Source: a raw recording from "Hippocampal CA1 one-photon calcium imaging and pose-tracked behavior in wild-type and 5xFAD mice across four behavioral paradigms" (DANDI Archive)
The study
The authors image dorsal CA1 in freely moving wild-type and 5xFAD mice in three open-field paradigms and a contextual fear task; in some paradigms mice received saline or MK-801. The collection was made for asking how CA1 cells represent place, movement, objects and context.

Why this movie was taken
It is one recording of many, not chosen for what it shows. Wild-type female H27, 8 months old, explores a 44 x 44 cm arena with four fixed objects, day 1 of 4. GCaMP6s (AAV, CAG promoter) brightens as calcium rises; imaging is through a GRIN lens. Left: fluorescence, fixed contrast. Right: local dF/F above each pixel's 30th percentile in the clip, diffuse background removed, black 0 to white +23.8%; field-wide changes show only on the left. Clip 0-59.43 s, starting 104 s into the session; 178 frames, each averaging 10 raw frames (about 0.34 s), so fast events are blurred. Pixels 2.53 µm; rigid motion correction; no bleaching correction; lossy compression. The animal is not shown. Scored visits: object 1, 20.3-21.4 s; object 2, 23.7-24.8, 30.0-31.0, 38.4-39.2 s; object 3, 3.4-6.1, 28.5-29.5 s; object 4, 10.8-12.0, 50.8-53.6 s. Mean speed per 2 s: 1-10 cm/s, lowest at 34-36 s.

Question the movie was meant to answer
Where and when does fluorescence change in the CA1 field, and do changes accompany movement, position or object visits?

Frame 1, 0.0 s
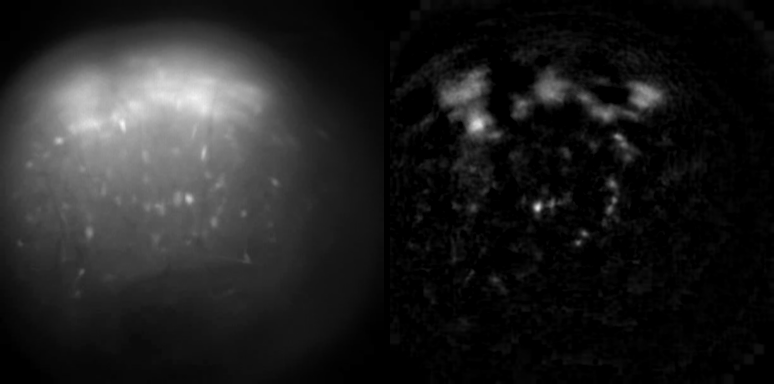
Dorsal CA1 turns input from CA3 and entorhinal cortex into sparse firing. In other work, many of its pyramidal cells fire in particular places, and others respond to speed, objects or context, while local interneurons limit how many fire together. Spikes open voltage-gated calcium channels, and GCaMP6s brightens as calcium rises, then fades over a second or more as calcium is cleared and the sensor unbinds it. The CAG promoter is not neuron-specific, so pyramidal cells, interneurons and possibly glia may all carry the sensor. The experiment asks whether these signals follow movement, position or visits to the four objects.

At this moment, before the first scored visit in the clip, a small subset of the tissue is above its own baseline. A compact mid-field source, probably a soma, is strongly elevated, as are a few small sources in a loose chain beside it, while many other spots with visible resting fluorescence stay near baseline. Within the brightly labelled band along one edge, broad patches are also raised; they probably pool out-of-focus cells and neuropil, so they cannot be assigned to single neurons. Thin bright streaks may be processes, and dark lines are probably vessels. One frame cannot show whether these signals are rising or decaying, or what drives them.

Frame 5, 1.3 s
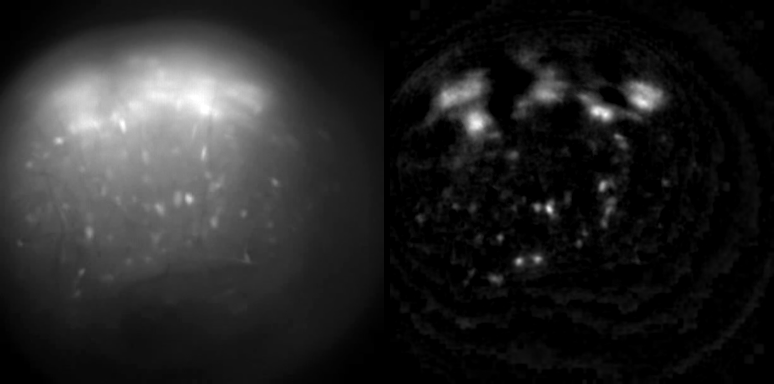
Single cells are switching on one after another here, not together. The mid-field soma that was brightest at 0.0 s dims steadily, so its calcium was already falling. Its immediate neighbour brightens sharply only in the last third of a second. Lower in the field, one compact source lights up by 0.7 s and a second beside it by 1.0 s. A source next to the loose chain peaks near 1.0 s and then eases. Each probably reflects a short burst of spikes: GCaMP6s rises within a frame or two, then clears over a second or more. Staggered onsets in adjacent cells argue against one shared input or a motion artefact driving all of them.

In the bright band, two patches toward one end climb gradually while the others hold nearly steady, so the band's pooled signal is not uniform either. The first scored object visit is still about 2 s away, so object contact cannot explain these onsets; position or movement could.

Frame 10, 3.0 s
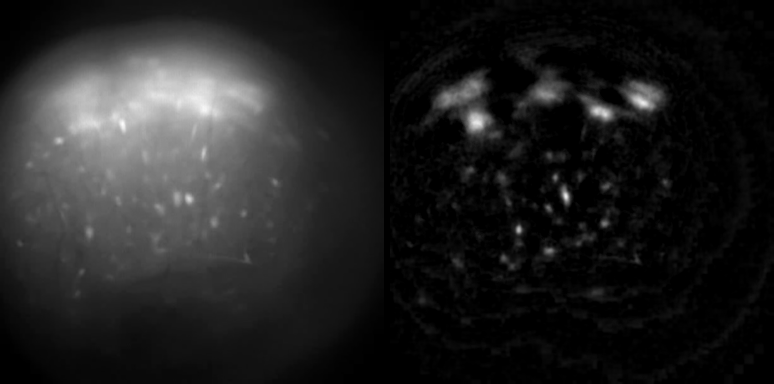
Active cells hand over again, with new transients overlapping older ones as these decay. The neighbour that switched on at 1.3 s is down to about half by 3.0 s, the lower pair is roughly halved by 2.0 s and gone by 3.0 s, and the loose chain dims more slowly. A compact cell between the mid-field group and the lower pair jumps up at 2.0 s, then decays gradually; a separate lower cell lights with it, and a second about 0.7 s later. One of the two brightest resting somata in mid-field switches on at 2.4 s, peaks near 2.7 s and is still high, while its partner stays near baseline, so strong resting fluorescence does not predict activity. Abrupt rises with slower falls fit brief spike bursts.

Thin processes sharpen in two distant places by 3.0 s, which may be a small focal shift rather than calcium. The band's patches barely change, suggesting a slow pooled signal. Object 3's visit begins at 3.4 s, so these onsets precede it; the approach path or movement could contribute, but this interval cannot test that.

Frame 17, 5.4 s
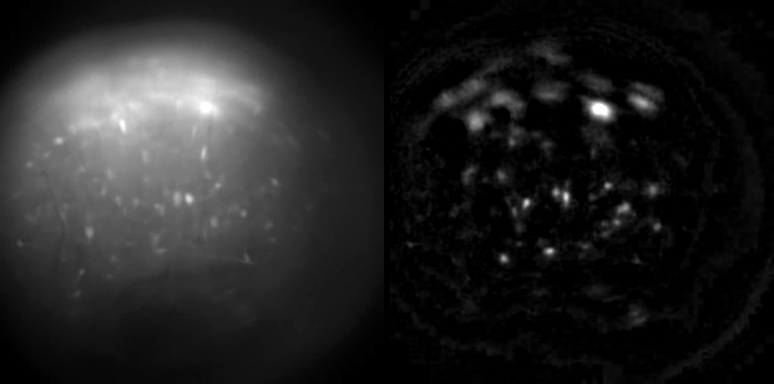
New cells join in while the mouse is at object 3, but not together, so contact did not trigger one shared burst. The two lower cells that first lit at 2.0-2.7 s, on approach, flare again from 3.7 and 4.0 s, peak near 4.4 s and fade by 5.4 s; they are separate from the lower pair active near 1 s. The mid-field soma that switched on at 2.4 s dims until about 4.0 s, then rises again with a close neighbour to a second peak near 5.0 s, probably from renewed spiking. The compact cell that switched on at 2.0 s decays almost to baseline, while another soma beside the mid-field group and a loose cluster on its other side brighten by 5.0-5.4 s.

One band patch holds steady to 4.7 s, then surges within two frames and is also brighter in raw fluorescence. My reading of the band as slow pooled signal fails for this patch: one or a few strongly firing, out-of-focus cells probably dominate it. Other large patches fade gradually.

Onsets 0.3-2 s into the visit could reflect object, place or slowing; two of these cells had already fired before contact, so contact was not needed to recruit them, and one visit cannot separate the alternatives.

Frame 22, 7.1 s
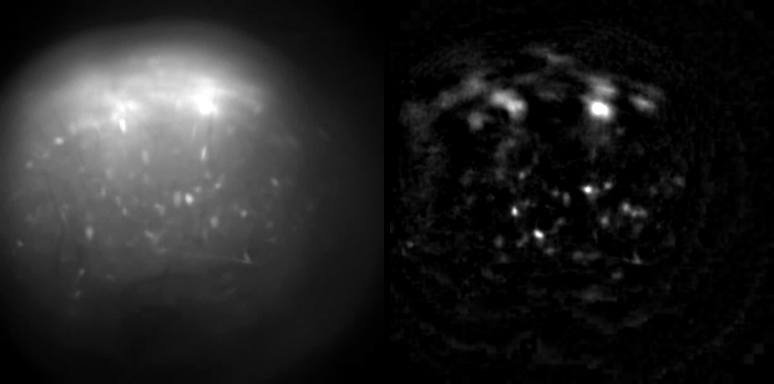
Activity passes to another set of cells as the mouse finishes its object 3 visit. One compact cell near the mid-field group switches on at 5.7 s and is still lit, though dimmer, at 7.1 s. A second, across the group, begins at 6.0 s and peaks around 6.4-6.7 s, while a third, lower cell appears faintly at 6.4 s and jumps at 6.7 s. Meanwhile the mid-field soma and its partner, the soma beside them and the lower pair fade, as expected if their spiking stopped and calcium is being cleared.

These onsets fall before, around and after the visit's end at 6.1 s, so departure did not trigger a shared burst; successive places along the path are possible, but untested.

In the band, the patch that surged stays at the display ceiling, but its raw fluorescence peaks near 6.0 s and is easing by 7.1 s, so its firing is probably already slowing. An adjoining patch and a separate arc-shaped one climb over about a second, and raw fluorescence there brightens too, while patches at the band's ends fade. Sustained or repeated firing of out-of-focus cells probably contributes, with scattered light possibly enlarging the patch beside the brightest source.

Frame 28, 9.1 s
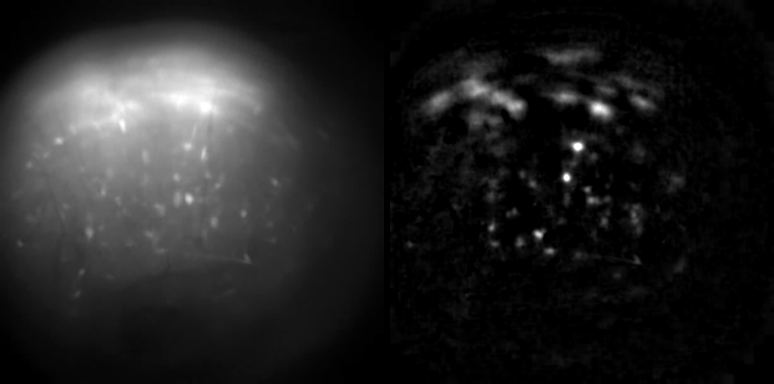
CA1 keeps passing activity between cells while the mouse is between scored visits, so these new onsets cannot be responses to object contact. A cell just below the patch that surged in the band brightens at 7.4 s, peaks near 7.7 s and decays. A nearby cell, barely visible in raw fluorescence at 7.1 s, appears faintly at 8.4 s and climbs steeply to 9.1 s, probably from a spike burst lasting several hundred milliseconds. Another below it jumps up only at 9.1 s.

The lower cell from 6.7 s fades until 7.7 s, then recovers to its first peak by 8.4 s, just after a neighbour some 50 µm away, one of the two that flared during the object 3 visit, peaks at 8.1 s. The recovery is as large as the first transient, so renewed spiking rather than the neighbour's scattered light interrupted its calcium clearance. The cells lit at 5.7 and 6.0 s keep fading.

In the band, the surged patch shrinks and dims, consistent with slowing spiking, while an adjacent patch and those toward the opposite end climb gradually. Successive positions or movement could drive this sequence, but the clip shows neither directly.

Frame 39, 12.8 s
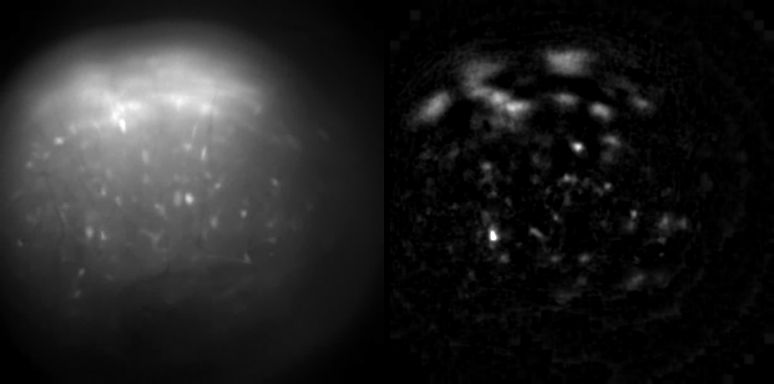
Object 4's visit (10.8-12.0 s) brings no shared burst, although two lower cells switch on early in it; otherwise it falls within the decline of transients that began earlier. The two compact cells below the band peak near 10 s, with the display ceiling hiding that both are already falling before contact. The lower one is down to about a third of its peak by 12.1 s, while the upper one dims more slowly and remains lit. Calcium clearance after the bursts explains both declines. The lower cell from 6.7 s brightens again by 10.1 s, before contact, suggesting renewed firing.

A small source above it appears at 11.1 s and soon fades, and one of the lower cells that flared around the object 3 visit rises again at 11.4 s. That cell has now fired around two objects and also before contact with the first, so it does not mark one object.

The strongest new event is a compact cell on the opposite side of the field, inconspicuous at 12.1 s, rising at 12.4 s and bright in both dF/F and raw fluorescence at 12.8 s. It switches on after scored contact ended, so departure or a new place is possible. As the older lower cell weakens it looks streak-like, so slight focal drift may contribute.

In the band, the formerly surging patch keeps subsiding while the arc-shaped one strengthens, so its pooled activity also shifts.

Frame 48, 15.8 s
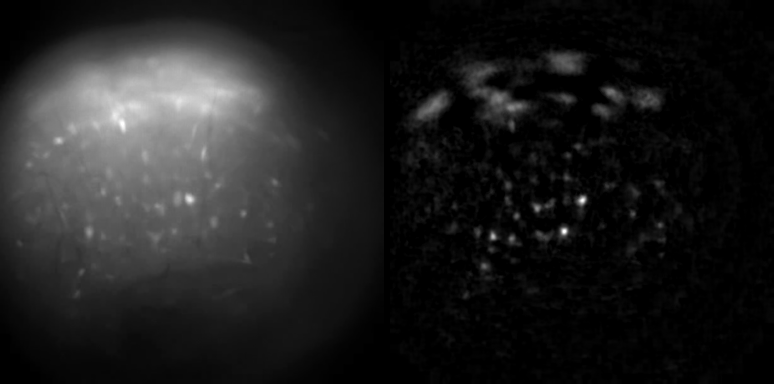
CA1 keeps handing activity from cell to cell although no object visit is scored between 12.0 and 20.3 s, so contact cannot be driving these onsets, and several of the cells are ones that fired earlier. The cell that switched on at 12.4 s falls to about a third of its peak by 15.4 s, consistent with calcium clearance after a brief burst. The upper cell below the band also fades, while a neighbour first visible at 12.8 s is brightest at 13.4-13.8 s and nearly gone by 14.8 s.

A lower mid-field cell, barely visible before, jumps up at 14.1 s and stays lit to 15.8 s, probably through repeated spiking plus slow GCaMP6s decay. Two familiar cells then return: the lower of the two below the band fires again weakly at 14.4 s, and the mid-field soma that opened the clip at 0.0 s relights fully by 14.8 s. Both then weaken. One of the brightest resting somata, the partner of the one active at 2.4 s, begins faintly at 15.4 s and lights strongly at 15.8 s. These staggered onsets could reflect successive places or movement, and the returns show that the relay reuses cells.

The band's formerly surging patch keeps weakening while smaller patches toward the opposite end strengthen. Dark vessels sharpen by 15.8 s, so slight focal drift may explain some of the faintest new spots.

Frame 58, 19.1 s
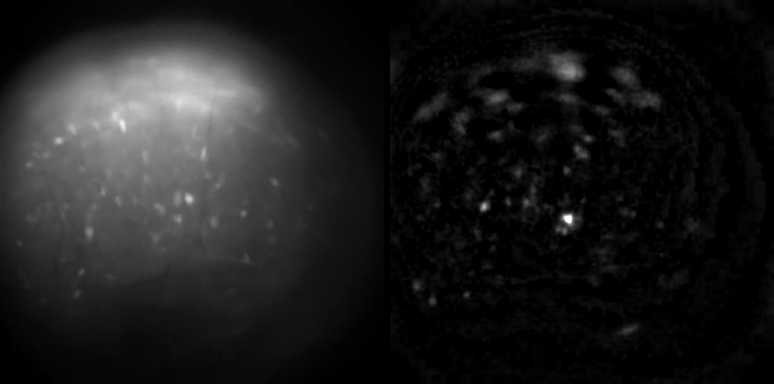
CA1 keeps recruiting cells one after another between visits, with object 1 not reached until 20.3 s, so scored contact cannot explain these onsets. A compact cell between the mid-field group and the band switches on by 16.5 s, with a faint streak extending toward the band, perhaps calcium in a dendrite. A source touching it lights by 17.5-17.8 s, at or beside the cell below the band that fired from 8.4 s, then both fade.

The lower mid-field cell from 14.1 s stays bright to 16.8 s, then gives way to a close neighbour that appears at 17.5 s, peaks at 18.1-18.5 s and is visible in raw fluorescence. The neighbour is still strong at 19.1 s, although its raw signal is already falling, as expected once the burst stops and calcium clears. The bright resting soma meanwhile returns almost to baseline. A cell across mid-field is newly lit at 19.1 s.

In the band, patches toward one end fade while a central one strengthens late. An elongated signal far from the band from 18.1 s could be a process or focal drift. Place or movement remains possible but untested.

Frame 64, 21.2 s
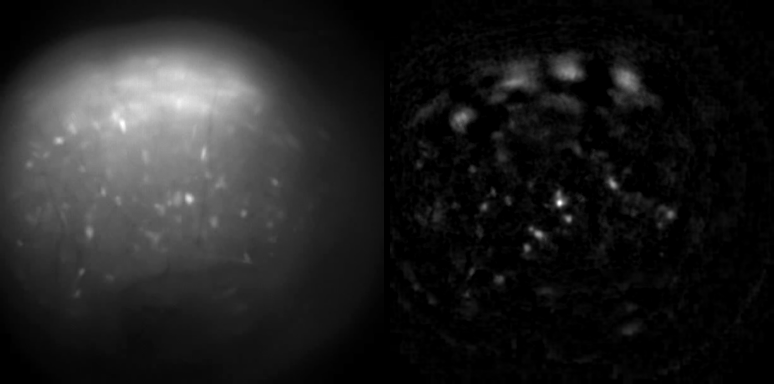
CA1 activity keeps changing hands as the mouse reaches object 1 (20.3-21.4 s), and several of the cells were already active on approach. The neighbour of the strongly lit mid-field cell appears at 19.5 s, is brightest around 19.8-20.1 s, then fades, while the older cell dims, consistent with less spiking and calcium clearance. Two smaller sources nearby also switch on before contact, at 19.5-19.8 s.

Other onsets fall within the visit. A cell beyond the nearby vessel lights abruptly at 20.5 s and begins to weaken, and a source farther out grows at 20.8-21.2 s. Beside the small pair, the lower cell that fired repeatedly from 6.7 to 12 s lights again at 21.2 s; its earlier firing began with no scored contact and continued past object 4, so it is not specific to object 1. Object, place or slowing could recruit these cells, but their staggered onsets do not suggest one shared contact response.

In the band, the patch at one end rises by 19.8 s, before contact; the patch at the opposite end climbs from 20.5 s and another follows. Out-of-focus cells probably contribute, though sharpening vessels suggest focal drift may add to the latest diffuse change.

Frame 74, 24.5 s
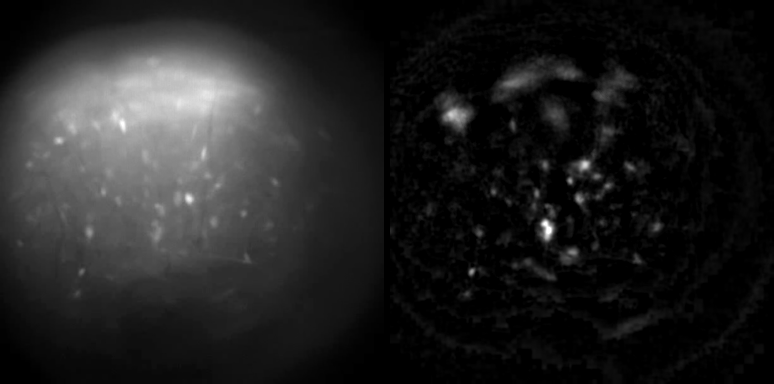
CA1 shifts to a different set of cells between leaving object 1 (21.4 s) and reaching object 2 (23.7 s). The mid-field cell that was strong at 21.2 s falls to a weak remnant by 22.8 s, and the cell beyond the nearby vessel also fades, consistent with calcium clearance after spiking. A compact cell close to that vessel is faint at 22.8 s but bright from 23.2 s, just before contact; it is down to about half by 24.5 s, so its burst was probably brief. A lower mid-field cell is then strongly lit at 24.5 s, in raw fluorescence too. Its onset, near 24.2 s, falls within the visit, so object, place or slowing could recruit it.

The band's end patch nearest these fields' edge strengthens by 22.8 s and holds, while the opposite end weakens, suggesting separate out-of-focus sources. Many small resting spots sharpen together from 21.8 s, and vessels and thin processes sharpen by 24.5 s, so focal drift or residual motion probably explains much of the apparent widespread recruitment.

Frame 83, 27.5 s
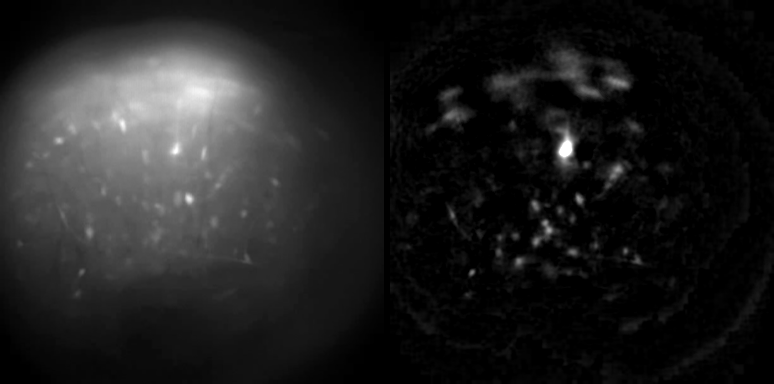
One CA1 cell fires ever more strongly as the mouse travels between object 2 (left at 24.8 s) and object 3 (28.5 s), so its onset is not a response to scored contact. This cell, just below the band, is inconspicuous at 25.5 s, clear by 26.2 s, and climbs to the display ceiling by 27.5 s, with raw fluorescence rising too. A climb of over a second suggests sustained or repeated bursting rather than one brief burst. A streak toward the band brightens with it, probably a proximal dendrite; scattered light may add the halo. Running through a place field could produce this ramp, but so could movement.

Meanwhile, the lower mid-field cell fades slowly to a remnant, and now resolves into at least two adjoining sources, so two cells may have been active. A neighbour lights by 25.5 s, then weakens.

In the band, the arc-shaped signal breaks up, while a central patch rises by 27.5 s, in raw fluorescence as well. Thin processes sharpening far from these cells again suggest focal drift.

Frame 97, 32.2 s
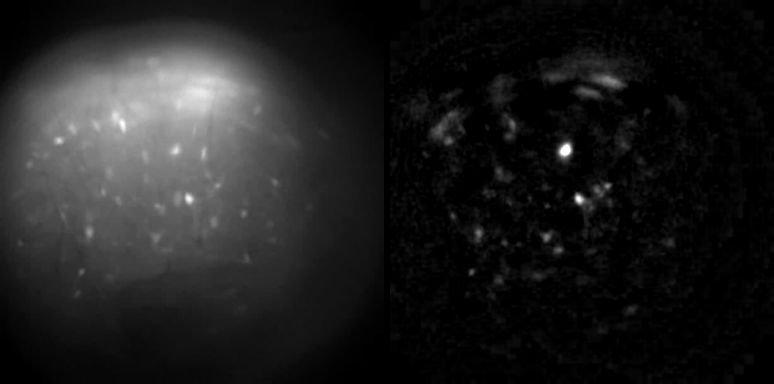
Two CA1 cells stay elevated while the mouse visits object 3 (28.5-29.5 s) and then object 2 (30.0-31.0 s), so neither follows a single contact. The cell below the band saturates the display throughout, but its raw fluorescence, over 50% above rest at 27.5-27.9 s, falls smoothly by about a quarter by 32.2 s as its halo and streak fade. Earlier transients in this clip fell to a third in about 2 s, and AAV-expressed GCaMP6s in mouse cortex halved in about 1.8 s (PMC4177405). This cell's spiking therefore probably tapers rather than stopping at once, although unusually slow calcium clearance would look the same. One of the brightest resting mid-field somata, the one that fired at 15.8 s, brightens by 28.2 s, before contact, and then holds, which suggests repeated firing. A thin process trailing from it may be a dendrite.

A neighbouring cell is more transient: it lights by 29.2 s, during object 3's visit, and is nearly gone by 31.6 s. Object, place or movement could each recruit it.

In the band, an end patch strengthens to 29.9 s, then fades, while the broad central signal subsides. Many small spots and distant processes also fade by 31.6 s, probably partly a reversal of the focal drift, so this is not clear evidence of network-wide silencing.

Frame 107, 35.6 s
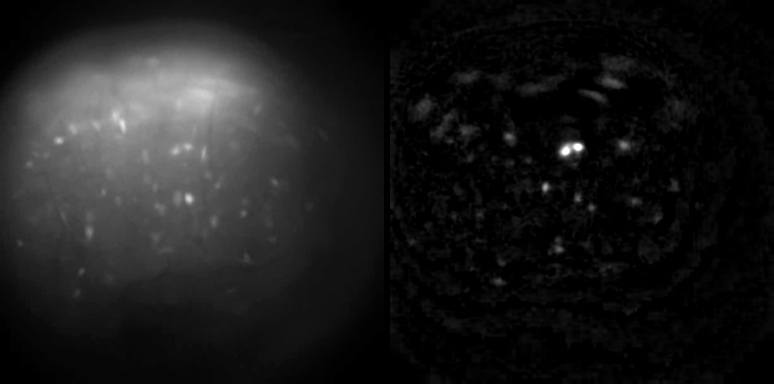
CA1's active set changes less as the mouse slows, with no scored contact between 31.0 and 38.4 s. The cell below the band still saturates the display, yet its raw signal keeps falling without a fresh rise, to just over half its peak by 35.6 s, 8 s after its climb. The whole episode therefore looks like one strong burst followed by tapering spikes or very slow clearance, not renewed bursting. A neighbour touching it appears faintly at 32.9 s, is strong by 33.9 s, peaks near 34.6 s and then starts to ease; it emerges as a separate spot in raw fluorescence, so scattered light from the first cell cannot explain it. It sits where the upper cell below the band fired at 9.1 s, so the same cell is probably active again. Its onset precedes the slowest period (34-36 s).

A cell across the field lights by 32.9 s, then fades from about 33.9 s. A small mid-field cell brightens by 33.9 s and weakens slightly by 35.6 s, while the bright resting soma declines nearly to baseline, consistent with calcium clearance.

No strong new cell appears from 34.6 to 35.6 s. Lingering in one place could slow the handover, but one pause cannot separate place from speed. Raw fluorescence drops across the whole field, by about 9% in the band and 13% in mid-field since 32.2 s, and fine detail softens. Less pooled activity at low speed could do this, but so could a focal shift; it is not particular to the band.

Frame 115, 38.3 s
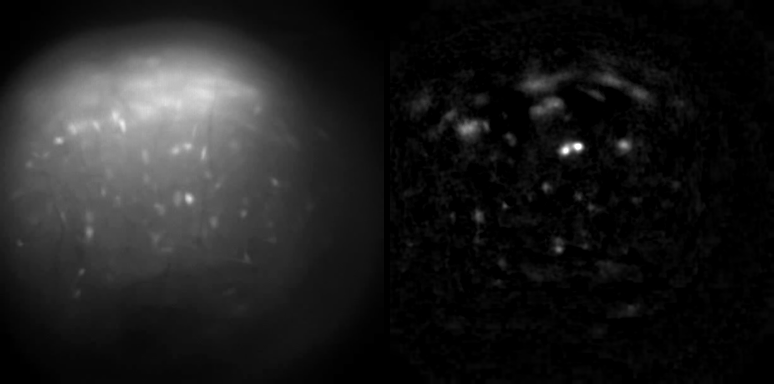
CA1's strongest signals still come from the same two cells, but only one of them shows fresh activity. The older cell of the touching pair keeps declining, to about 40% of its peak by 38.3 s, as its calcium clears. Its partner recovers slightly from 36.3 s to a second peak near 36.9 s, which suggests renewed spiking, then eases; the display ceiling hides both changes. These events precede object 2's visit at 38.4 s, so scored contact cannot explain them. A small mid-field cell switches on at 35.9 s, in the slowest period, and fades by 38.3 s, a shorter event more like a single burst. The cell across the nearby vessel, already lit at 32.9 s, instead strengthens gradually after 37.3 s.

Raw fluorescence now recovers across the field, by about 13% in the band and 11% in mid-field since 35.6 s. On top of this, a band patch near one end climbs from 36.9 s, a central patch nearest the pair follows, and an arc spreads by 38.3 s. These different time courses suggest several out-of-focus sources rather than one uniform rise. The recovery follows the slowest period (34-36 s), so renewed movement could contribute, as could a new place. Many small spots weaken together, which focal drift or background removal could partly explain.

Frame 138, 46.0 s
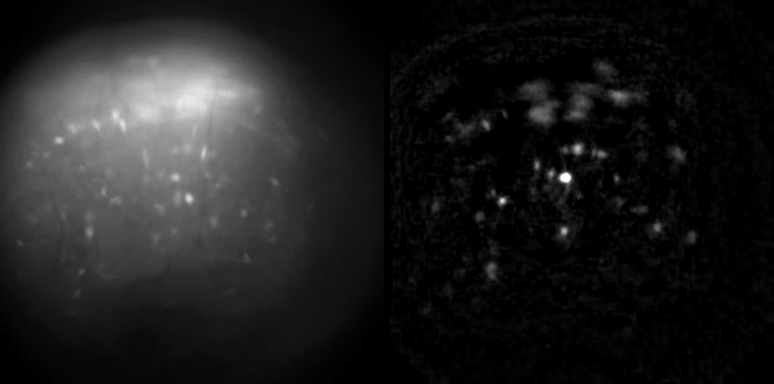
CA1 lets its long-lit pair fade and recruits others, some of them cells that have fired before. The older cell of the touching pair continues the slow decline that began at 28 s, while its partner falls faster from about 38 s and is nearly gone by 42.6 s; only a faint remnant of the older cell is left by 44.7 s. Their different courses suggest that each cell stopped spiking on its own schedule; the mouse leaving a place is one possible reason. Two lower cells switch on at 38.6-38.9 s, just inside object 2's visit (38.4-39.2 s), and are weak by 41.0 s; object, place or a change of speed could recruit them. Others replace them by 41.0 s, one lasting past 42.3 s.

After a quiet 42.6-44.7 s, the lower of the two cells that fired below the band at 9.1 s switches on again at 45.0 s, peaks near 46 s and stands out in raw fluorescence, so a strong burst is likely. A weaker source lights with it, at or beside the pair's faster-fading partner, which was the other cell active at 9.1 s. The lower mid-field cell from 14.1 s follows at 46.0 s. No contact is scored then, so part of the earlier set may be recruited together again; processes sharpen too, so focal shift may add some faint spots.

In the band, a patch beyond the centre strengthens to about 42.3 s and fades, while one nearer the cells emerges by 44.7 s, again suggesting separate out-of-focus sources.

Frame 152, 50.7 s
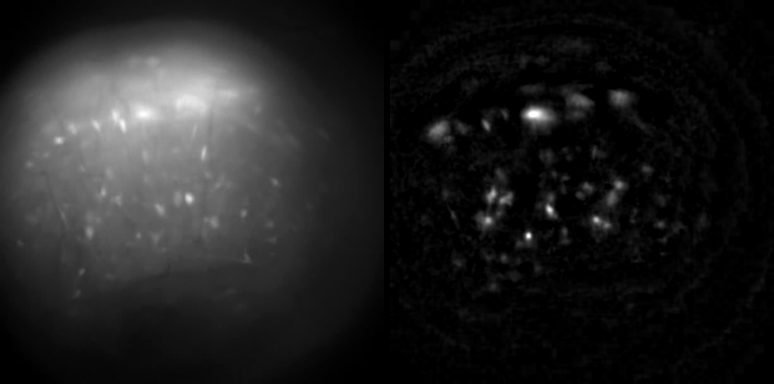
CA1 hands its strongest activity from the mid-field cell to a source inside the band, all before object 4's visit begins at 50.8 s, so scored contact cannot explain it. The mid-field cell's raw signal peaks at 46.3 s, halves by 48.0 s behind the display ceiling, is a weak remnant by 49.0 s and is almost gone by 50.0 s, consistent with calcium clearance after a burst. A lower cell, the one first lit at 14.1 s, peaks near 46.7 s and declines similarly.

The band source climbs from 46.3 s, peaks near 47.7 s and then eases only slightly to 50.7 s, forming a compact bright spot in raw fluorescence too. Holding most of its peak for three seconds, while the mid-field cell lost nearly all of its own, suggests sustained firing by one or a few cells, with scattered light forming the surrounding halo. A patch at one end of the band strengthens later, by 50.0-50.7 s.

A lower cluster appears at 48.3 s, weakens at 50.0 s and returns at 50.7 s, when a compact cell also lights. Vessels and processes sharpen then, so focal shift may explain part of the cluster's return; the compact cell more likely reflects a new burst.

